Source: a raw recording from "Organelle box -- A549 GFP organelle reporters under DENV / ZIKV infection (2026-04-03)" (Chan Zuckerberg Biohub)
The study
Live A549 human lung adenocarcinoma cells, each well carrying one GFP-tagged organelle marker (LAMP1, NCLN, PNPLA2, RPL36, GOLGA2 or MAP1LC3B), were imaged in 3D every 6 h on a spinning-disk confocal. Conditions were dengue virus, Zika virus and two uninfected replicate wells.

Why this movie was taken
It is one of 9 PNPLA2 fields from dengue well C3, part of a collection pairing organelle reporters with label-free images; it was not chosen for what it shows. Left, grey: GFP-tagged PNPLA2, listed as a lipid droplet marker, as a maximum projection that may not span the cells' whole depth (reduced in size, gamma 0.7, fixed contrast; brightest parts can saturate). Right: the same field in label-free phase reconstructed from brightfield, one plane. Four frames: 0, 6, 12 and 18 h after the first frame. Filming began a few hours after virus was added; exact delay and dose are not given. 0.352 µm per pixel. No channel reports which cells are infected. Cells can move, divide or detach unseen between frames. Bleaching, drift and focus are uncorrected. Fields of one well may overlap and are not independent replicates.

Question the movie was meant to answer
In a dengue-exposed well, do the GFP-PNPLA2 signal and the cells' number, shape and texture in phase change over 18 h, and if so how, compared with uninfected and Zika wells?

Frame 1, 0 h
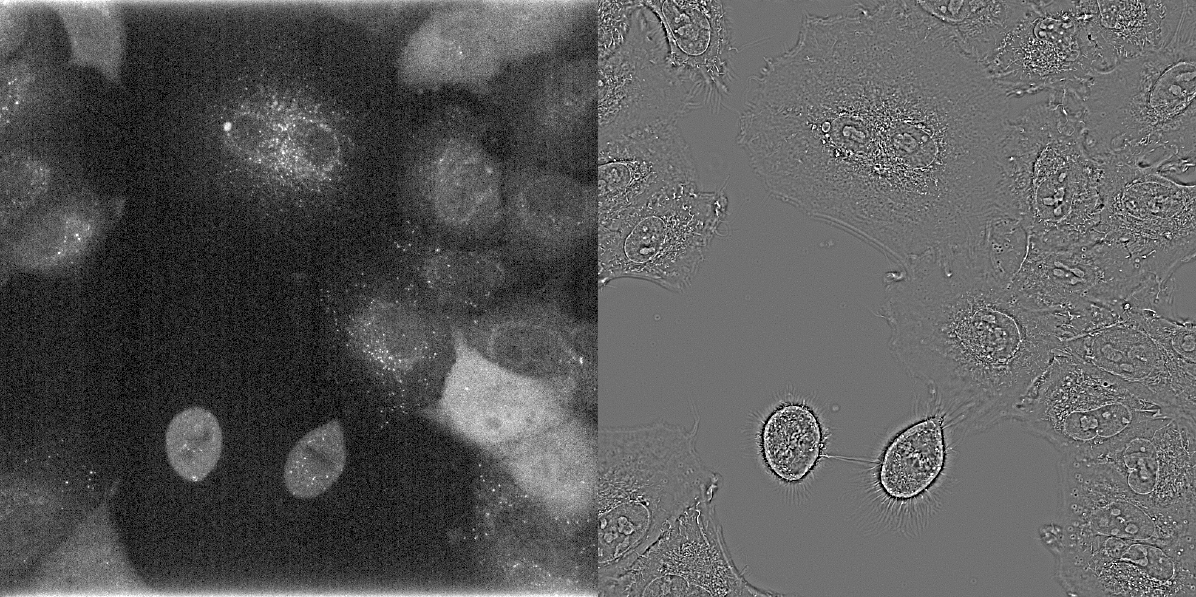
These A549 lung epithelial cells carry GFP on PNPLA2 (ATGL), the lipase that makes the first cut in stored triglyceride. From other work, PNPLA2 moves between a cytosolic/ER pool and the lipid droplet surface, where its co-activator ABHD5 stimulates it to release fatty acids for oxidation and membrane synthesis. Dengue virus replicates on remodelled ER, its capsid protein binds droplets, and infection can drive droplet breakdown, so the experiment asks whether the PNPLA2 pattern and cell health shift over 18 h.

At the start, the culture is a mostly healthy, subconfluent sheet of flat cells with clear nuclei and nucleoli. PNPLA2 distribution already differs widely between cells. A very large, apparently binucleate cell concentrates puncta around its nuclei, where phase shows dense granules, and a neighbour has scattered dots, probably droplets. Other cells hold a bright, even signal across cytoplasm and nucleus, suggesting a large soluble pool of the fusion or free GFP.

Two rounded cells keep retraction fibres and a thin strand between them. A dark bar across one could be a metaphase plate excluding GFP, so mitosis is likelier than death. Nothing yet identifies infected cells, and this variation is the baseline for later changes.

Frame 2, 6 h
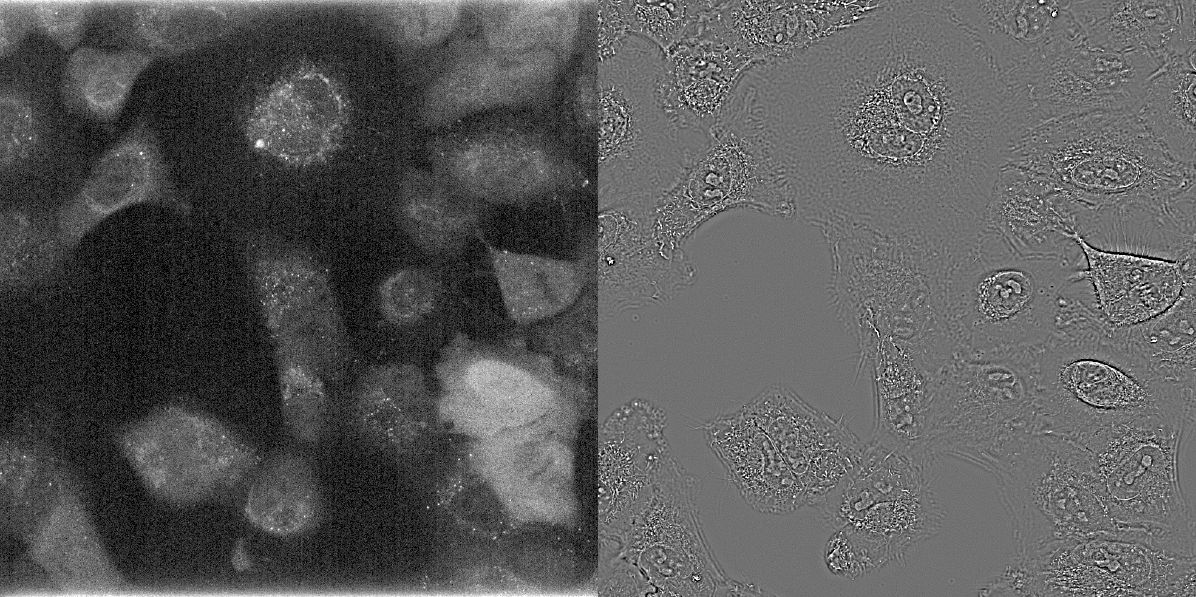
The culture is still growing and moving, with no sign of widespread virus-induced death. The two rounded cells have been replaced by flattened, attached ones: a broad angular body holding two closely pressed nuclei, either adjoining daughters or one binucleate cell, and beside it a cell with one clear nucleus and a small granular lobe or fragment that shows none. This fits respreading after mitosis, but three clear nuclei do not establish two completed divisions, and none was filmed.

The giant cell has drawn its nuclei from about 20 to 15 µm apart, and its PNPLA2 puncta and phase granules now form a compact collar around them. Its microtubules and motors probably gathered the organelles; dengue also reorganises perinuclear membranes, but one cell cannot separate this from ordinary repositioning.

To the right, an angular, high-contrast cell has pulled in, keeping retraction fibres and a thin process. A dark GFP-poor band inside is probably aligned chromosomes; a cell of this form, with such a band, also appears in an uninfected well, so stress is the weaker reading. Elsewhere, bright PNPLA2 puncta fall from 78 to 44 while diffuse signal persists. Uninfected fields also lose puncta over these 6 h, so the drop is no evidence for dengue-driven droplet use.

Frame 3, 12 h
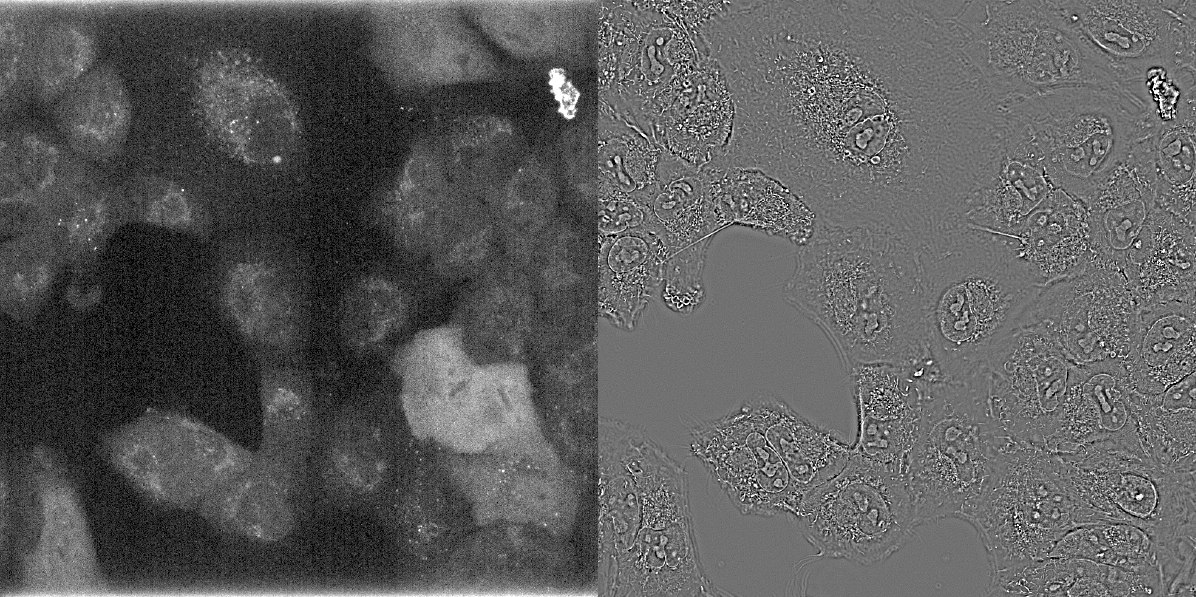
The sheet is still filling in: more nucleated, well-spread cells crowd the right side and the upper edge of the open gap, through migration and probably division, and bare substrate falls from about 16 to 12% of the field. The lower angular body still shows its two nuclei, with PNPLA2 mottled around them; adjoining daughters or one binucleate cell both remain possible.

The giant cell's collar has loosened into an elongated cloud extending to one side of its nuclei, so the earlier compaction was reversible and is weaker evidence for virus-driven remodelling. The central cell beside the gap, if it is the same one, shows far fewer bright puncta. Droplet consumption or focus could do this; uniform bleaching is unlikely, because the brightest cells have kept their diffuse signal.

Those cells keep an even signal with dark slits that coincide with nucleoli in phase, where soluble GFP is excluded. The brightest patch now holds two equally bright, single-nucleus neighbours where one such cell lay, possibly an unseen division.

A shrunken, lumpy body, dense in phase and saturating in the GFP channel, has appeared at upper right. It is probably a dead-cell remnant, perhaps autofluorescent, rather than PNPLA2 induction. Flat cells now occupy the angular cell's place, as respreading after mitosis would leave. Widespread death is still absent.

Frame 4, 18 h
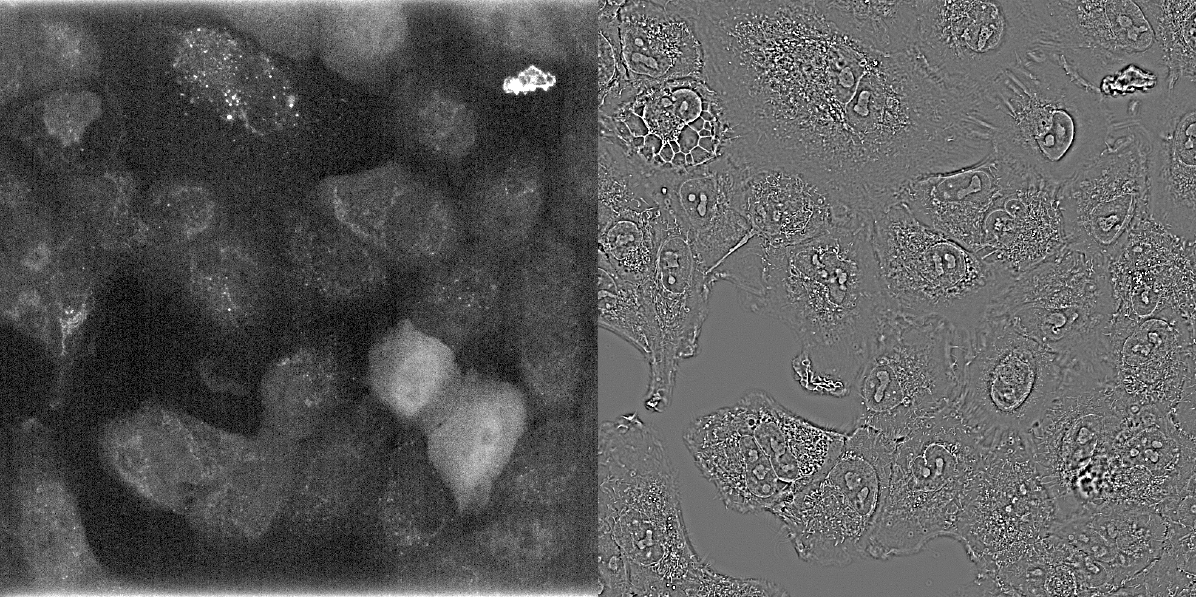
The sheet stays alive and keeps closing the gap, with bare substrate down to about 6%: cells at its left edge now stretch a tapering process into it, with PNPLA2 gathered at its base and streaked along it. The new event is one upper-left cell packed with large clear vacuoles around a still-defined nucleus; granular cells lay there 6 h earlier. GFP marks a compact region including the nucleus, with no clear rims around the vacuoles, so swollen endolysosomes or ER are likelier than PNPLA2-coated droplets. Zika can provoke ER-derived vacuolation [PMC6971992], and no such honeycomb appears in three uninfected fields, but a single unlabelled cell could equally be stressed for another reason.

The giant cell's brightest PNPLA2 puncta have about doubled in contrast while its total signal is nearly unchanged. Enzyme may be redistributing onto droplets or into lysosomes, although sharper focus could contribute; more PNPLA2 is not needed.

The brightest area now resolves into two compact, largely separated cells, probably already neighbours at 12 h, retaining equally bright diffuse GFP over a smaller spread. A dense granular mass, possibly debris or a dying cell, lies over one edge. The saturated body has turned and shifted, as a loose remnant would. Bright puncta elsewhere are no fewer than at 12 h, so there is no new field-wide loss.

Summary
PNPLA2 (ATGL) starts triglyceride breakdown at the lipid droplet surface and, in other work, exchanges with ER and cytosolic pools. Dengue could tap this system, because it replicates on remodelled ER and can promote droplet consumption by lipophagy [PMC8175637]. At 0 h, PNPLA2 already ranged from scattered or perinuclear puncta to an even signal through cytoplasm and nucleus. Two rounded cells were replaced by 6 h by a flattened group with three clear nuclei, consistent with mitosis and respreading, though no division was filmed. Cells filled most of the open gap, bare substrate falling from about 26 to 6% of the field, probably by migration and proliferation. A giant, apparently binucleate cell gathered its nuclei and organelles into a perinuclear collar at 6 h, loosened it by 12 h, and showed brighter, more distinct PNPLA2 puncta at 18 h without a rise in total signal. A saturated, probably dead remnant appeared at 12 h, and one heavily vacuolated cell at 18 h, but most cells remained attached and nucleated.

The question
Partly. The population becomes more crowded and spreads into the gap, without widespread rounding or detachment. Bright puncta outside the giant cell fall from 78 to 44 by 6 h, then to 28 and 32; the giant cell's puncta instead intensify at 18 h. The brightest cells keep their diffuse signal, so simple bleaching is a poor explanation, but focus and cell movement interfere. Compared with three uninfected fields, one Zika field and a second dengue field, none of the field-wide trends is specific to dengue: bare substrate shrinks in every field to about 1–5%, early puncta loss occurs in every field, mean signal per covered area shifts by less than about 10% above background either way, and phase texture sharpens by 18 h in most fields, including two of three uninfected. The honeycomb cell has no counterpart in the uninfected fields, and the Zika field has a few large clear vacuoles at 18 h, but these are single cells. The second dengue field also has a blebbing, probably dying cell at 6 h. With one dengue well and no infection marker, no change can be assigned to dengue, and an early effect could predate filming.

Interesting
1. The vacuolated cell (18 h) keeps a defined nucleus and lacks clear PNPLA2 rims around its vacuoles. This could reflect ER-derived vacuolation, endolysosomal swelling or macropinocytosis. The vacuoles are clear, but their origin is unknown. Dengue NS3 or dsRNA staining with ER and LAMP1 markers, plus counts over many uninfected fields, would test this.

2. The giant cell's nuclei come together from about 20 to 15 µm by 6 h and stay close while its organelle cloud spreads out again by 12 h. Nuclear and organelle positioning may therefore be partly separate. I am moderately confident in the movement, not the mechanism. Faster imaging with tubulin and centrosome labels, and dynein inhibition, would test it. At 18 h its puncta roughly double in contrast at constant total signal, which suggests redistribution or sharper focus; a neutral-lipid dye and LAMP1 would show whether they are droplets or lysosomes.

3. The brightest cells keep diffuse PNPLA2, including over the nucleus, through 18 h, and similar cells occur in uninfected and Zika wells, so the pattern needs no infection. High expression may exceed droplet binding, or free GFP may be present. The pattern is clear, the cause uncertain. Anti-PNPLA2/GFP blots, sorting by brightness, oleate loading and photobleaching recovery could separate these.

